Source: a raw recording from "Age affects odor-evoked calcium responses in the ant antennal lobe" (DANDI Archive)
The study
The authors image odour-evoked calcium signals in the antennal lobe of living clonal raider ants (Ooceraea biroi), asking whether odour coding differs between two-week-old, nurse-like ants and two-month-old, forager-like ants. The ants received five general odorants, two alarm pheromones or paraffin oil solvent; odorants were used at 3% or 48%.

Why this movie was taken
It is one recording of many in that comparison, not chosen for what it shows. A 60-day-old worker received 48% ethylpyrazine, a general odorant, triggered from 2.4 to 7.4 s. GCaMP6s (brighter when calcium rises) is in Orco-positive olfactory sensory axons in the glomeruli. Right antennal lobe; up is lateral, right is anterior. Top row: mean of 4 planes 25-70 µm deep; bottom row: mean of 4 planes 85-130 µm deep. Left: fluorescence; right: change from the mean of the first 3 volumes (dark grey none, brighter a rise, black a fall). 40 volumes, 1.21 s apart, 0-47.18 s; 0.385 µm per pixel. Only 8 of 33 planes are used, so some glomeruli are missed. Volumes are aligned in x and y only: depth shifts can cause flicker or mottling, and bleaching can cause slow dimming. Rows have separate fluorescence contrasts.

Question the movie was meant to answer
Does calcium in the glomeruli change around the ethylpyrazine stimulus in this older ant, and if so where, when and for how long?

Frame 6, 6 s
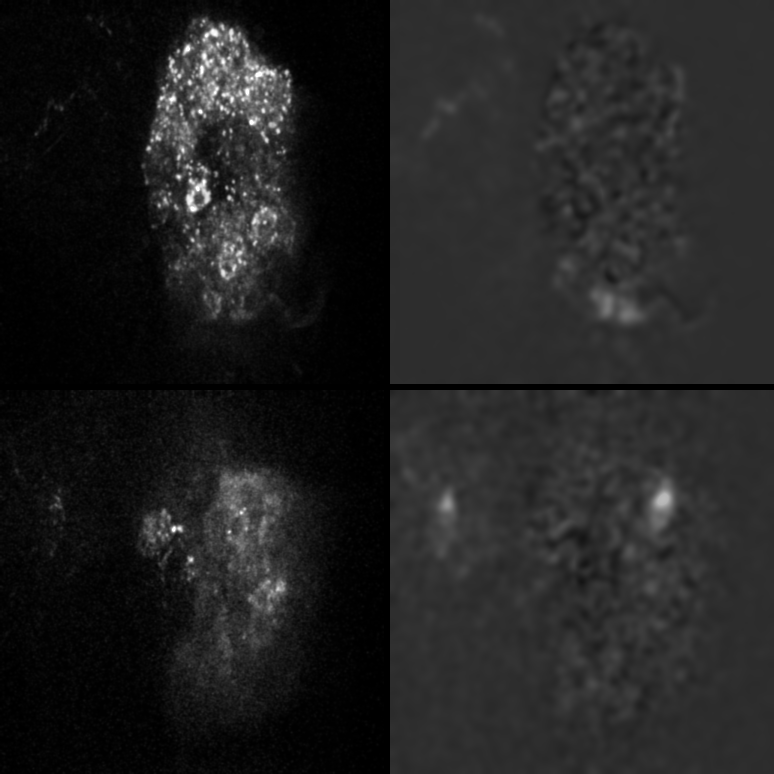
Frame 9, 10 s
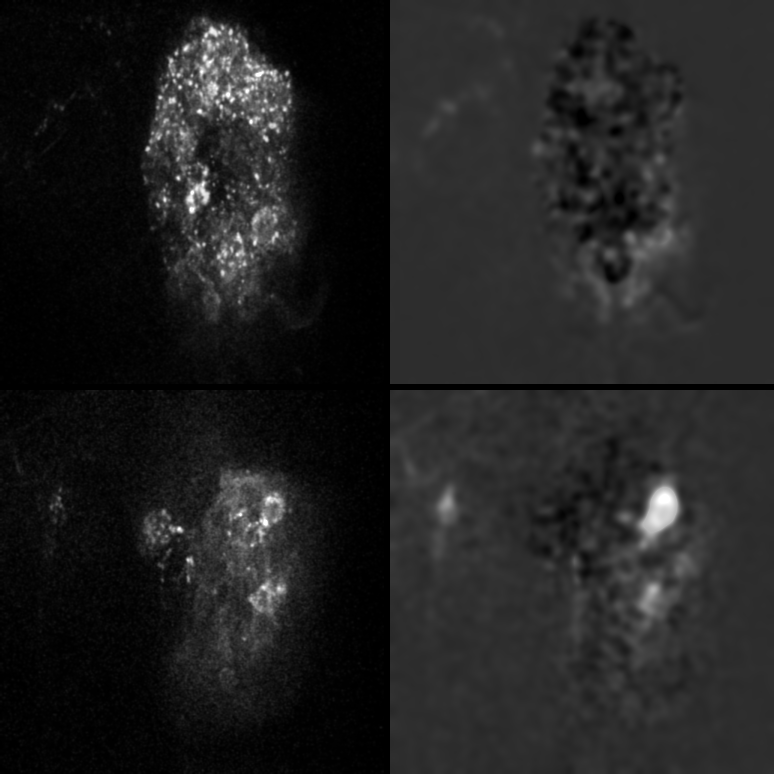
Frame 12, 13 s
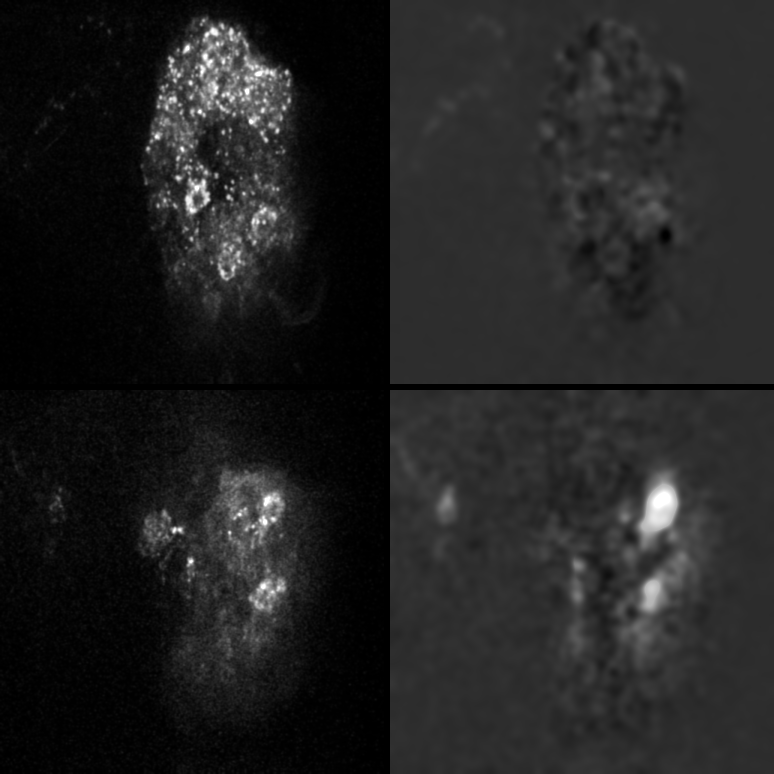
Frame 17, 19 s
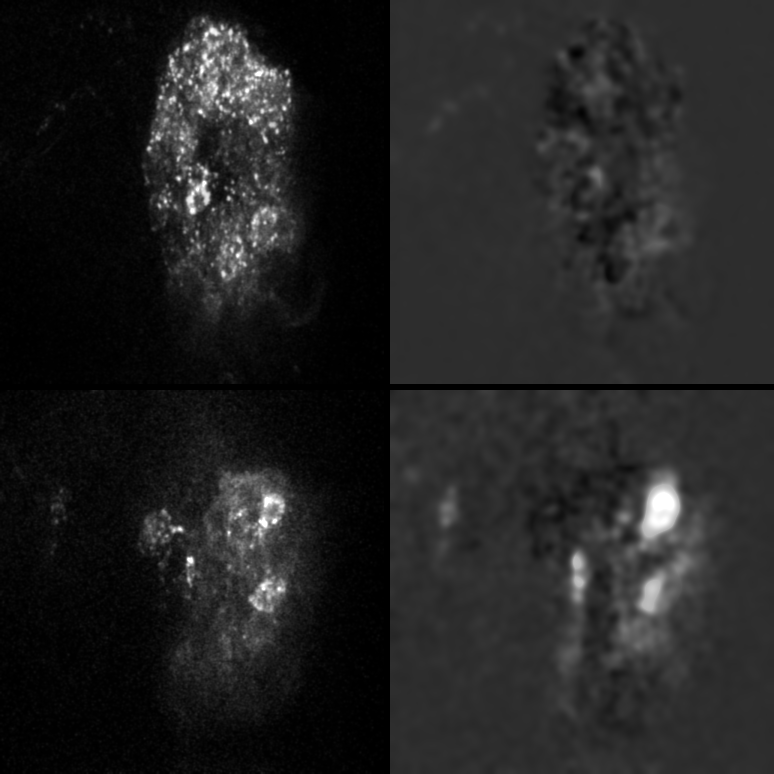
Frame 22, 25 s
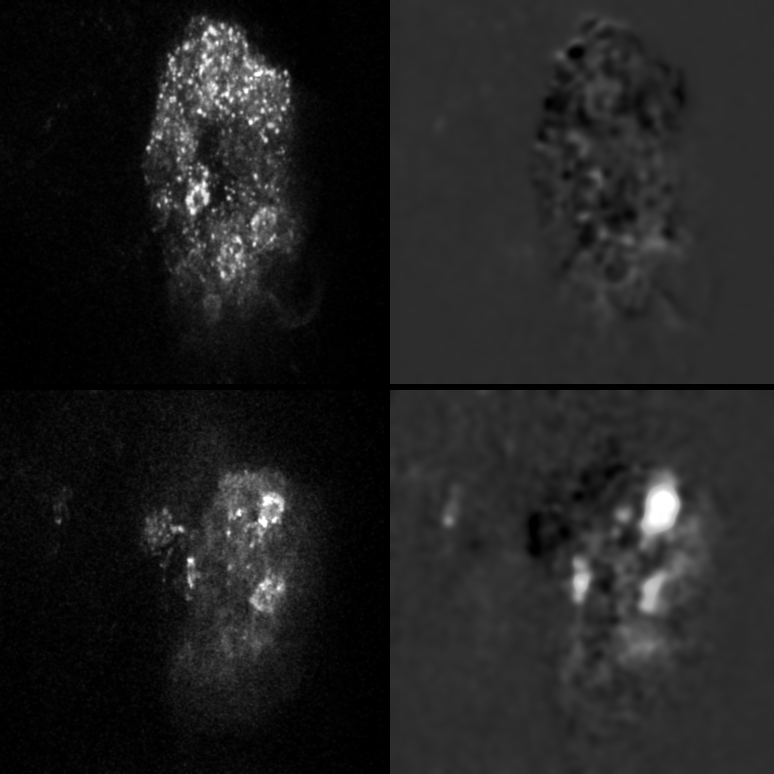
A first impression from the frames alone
Presynaptic calcium keeps climbing after the odour trigger and never recovers. Seen: the terminals are quiet at 5 s, clear at 6 s and still rising at 10-12 s. They creep up to about 22 s and stay high at 47 s, almost 40 s after the trigger closed at 7.4 s. Known: GCaMP6s decay takes seconds, so the indicator alone cannot hold this signal. Inference: the axons keep being driven by ethylpyrazine retained in the tubing, on the cuticle or in sensillar lymph, or by self-sustained firing, or calcium extrusion from the terminals is overwhelmed. The slow second rise after the trigger is harder to explain by indicator kinetics than the plateau is. It would fit odour still accumulating, or terminals released from inhibition. In the earlier comparison, the same site in this ant also stayed high in a second ethylpyrazine recording.

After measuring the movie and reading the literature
A smell signal that far outlasts the smell
In three of three ants given ethylpyrazine, a five-second puff switched on what looks like the same small spot in the brain's smell centre, and half or more of that signal remained about 35-40 seconds after the puff; why it lasts is untested.

In 4 of 4 ethylpyrazine recordings from 3 of 3 ants, one deep, anterolateral glomerulus brightens within seconds of the odour and keeps more than half of its signal to the end of the recording. What keeps it up is untested: no vapour measurement, solvent trial, 3% dose or spike recording was available.

In the main movie, fluorescence is flat until 5 s, up 60% at 6 s, 2.6-fold above baseline at 10.9 s and 3.4-3.75-fold above from frames 20 to 39. Never-saturated pixels show the same course. The change panel clips and should not be used for the plateau. A surrounding ring shows drift; after dividing it out, the response is mostly complete by 11 s, rises modestly to about 20 s, then holds at 93%. The built-in delivery delay probably puts part of the post-trigger rise inside the true odour pulse (inference). The second rise is missing in this ant's other trial, so 'keeps climbing' is overstated. In one ant the raw signal falls to 54% of its earlier level, and to 76-90% with ring correction.

'Never recovers' is true only within 47 s: in the one ant with three trials, the glomerulus starts each at a similar resting level.

Isopropanol in that ant gives a roughly sixfold to eightfold smaller response with the same footprint, also persistent. A small persistent response makes a saturated indicator less likely, but weakens any idea that persistence is special to ethylpyrazine. Ethanol, in one other ant, gave nothing at a site matched by eye.

Nor is persistence special to this glomerulus. Away from it, 4 of 7 other responding deep patches in the ethylpyrazine movies also keep at least 70%, while 3 of 7 decline to half or less. One upper-panel isopropanol patch recovers fully, which shows the preparation can report recovery, but at a different depth and with a different odour.

The ordinary account is therefore favoured: odour at a 48% dose clearing slowly, with receptors of different sensitivity releasing at different times. A slow-stopping receptor, or slow presynaptic calcium, remains possible. Both have precedents in flies: minutes of firing after a half-second pulse, with pyrazines cited as similar, and presynaptic calcium that outlasts voltage at high dose. Averaging four planes could mix glomeruli and shape the second phase, but could not create the time-locked step. The source paper does not describe this response in the passages read, and ethylpyrazine activated none of its focal glomeruli. I judge it a repeatable example of a known kind, with modest interest.

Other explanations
1. Retained odorant, the mundane cause. FOR: 48% dose; no vapour measurement described; several other responding patches persist too; isopropanol persists at the site. AGAINST: constant 600 mL/min air; 3 of 7 other deep ethylpyrazine patches decline to half or less. ~0.5.

2. Receptor-specific slow termination (supersustained response). FOR: known in flies, minutes after a 0.5-s pulse, pyrazine ligands cited as similar; same position in 3 of 3 ants. AGAINST: isopropanol also persists here, unless it is carry-over; other patches persist too. ~0.2.

3. Slow presynaptic calcium clearance or indicator, without firing. FOR: fly presynaptic calcium outlasts presynaptic voltage at high dose; would affect many glomeruli, as seen. AGAINST: plateau as flat at about 0.3 as at 2.5 amplitude, though averaging over planes dilutes amplitude and weakens this. ~0.2.

4. Depth drift, bleaching or display. Contributes to main's creep and to upper-panel patches; a site near (188,190) brightens at different late times in three trials. Cannot explain a ring-shaped, time-locked onset in four movies. ~0.05.

5. Release from inhibition or self-sustained firing. No direct evidence; the small second phase is absent in 1 of 4 movies. ~0.05.

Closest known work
Nearest opened: PMC4735300. Drosophila Or42b neurons fire tonically for minutes after a 0.5-s pulse of some odorants, receptor-specifically; the text likens this to pyrazine ligands of Or33a and Or59b. Same: prolonged receptor-neuron activity after a brief odour. Differs: spikes in fly sensilla, with receptor-specificity tested. Left as new: only the example in ant axon calcium at one position, ethylpyrazine, 3 of 3 ants, cause untested.

Montague et al. 2011, 'some supersustained' (PMC3116233; attempted, not in the open collection; known only from its citation in PMC4735300): probably closest for pyrazines; unverified.

PMC4994068 (opened): high doses prolong peripheral firing, and presynaptic GCaMP6f calcium is sustained even where presynaptic voltage ends sharply. Differs: fly, 1-s pulse, seconds scale.

PMC5960692 (opened): prolonged ORN-axon calcium occurs in flies, but positive responses in most glomeruli return within the 20-s recording.

PMC2841603 (opened): Camponotus projection neurons return over seconds, sometimes with a prolonged tonic component. Differs: second-order cells, 1-s pulses.

PMC11265976 (opened): same dataset; slower 3-hexanone decline in PGb of old ants.

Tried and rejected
Saturation as the source of the plateau: rejected with never-saturated pixels. Drift or bleaching as the source: rejected by five ways of correcting and three ROI sizes, but accepted as part of main's creep and as the reason the exact fraction in 16048387 is uncertain. Indicator ceiling: made less likely, not excluded, by an equally persistent small response. Permanently raised baseline: rejected in one ant. Persistence as special to this glomerulus: tested and not upheld. Upper-panel patches (10 in 16043239 plus isopropanol) mostly persist but are contaminated by depth motion, so were not counted (the actual number in 16043239 is 8 and in isopropanol 4). Ethanol patches (4 in all, none persisting) were treated as likely motion. Fast transient spots outside the lobe (x about 35-60) appear in several trials including ethanol (map); tissue unknown, not used as the control. Trial order could not be recovered.

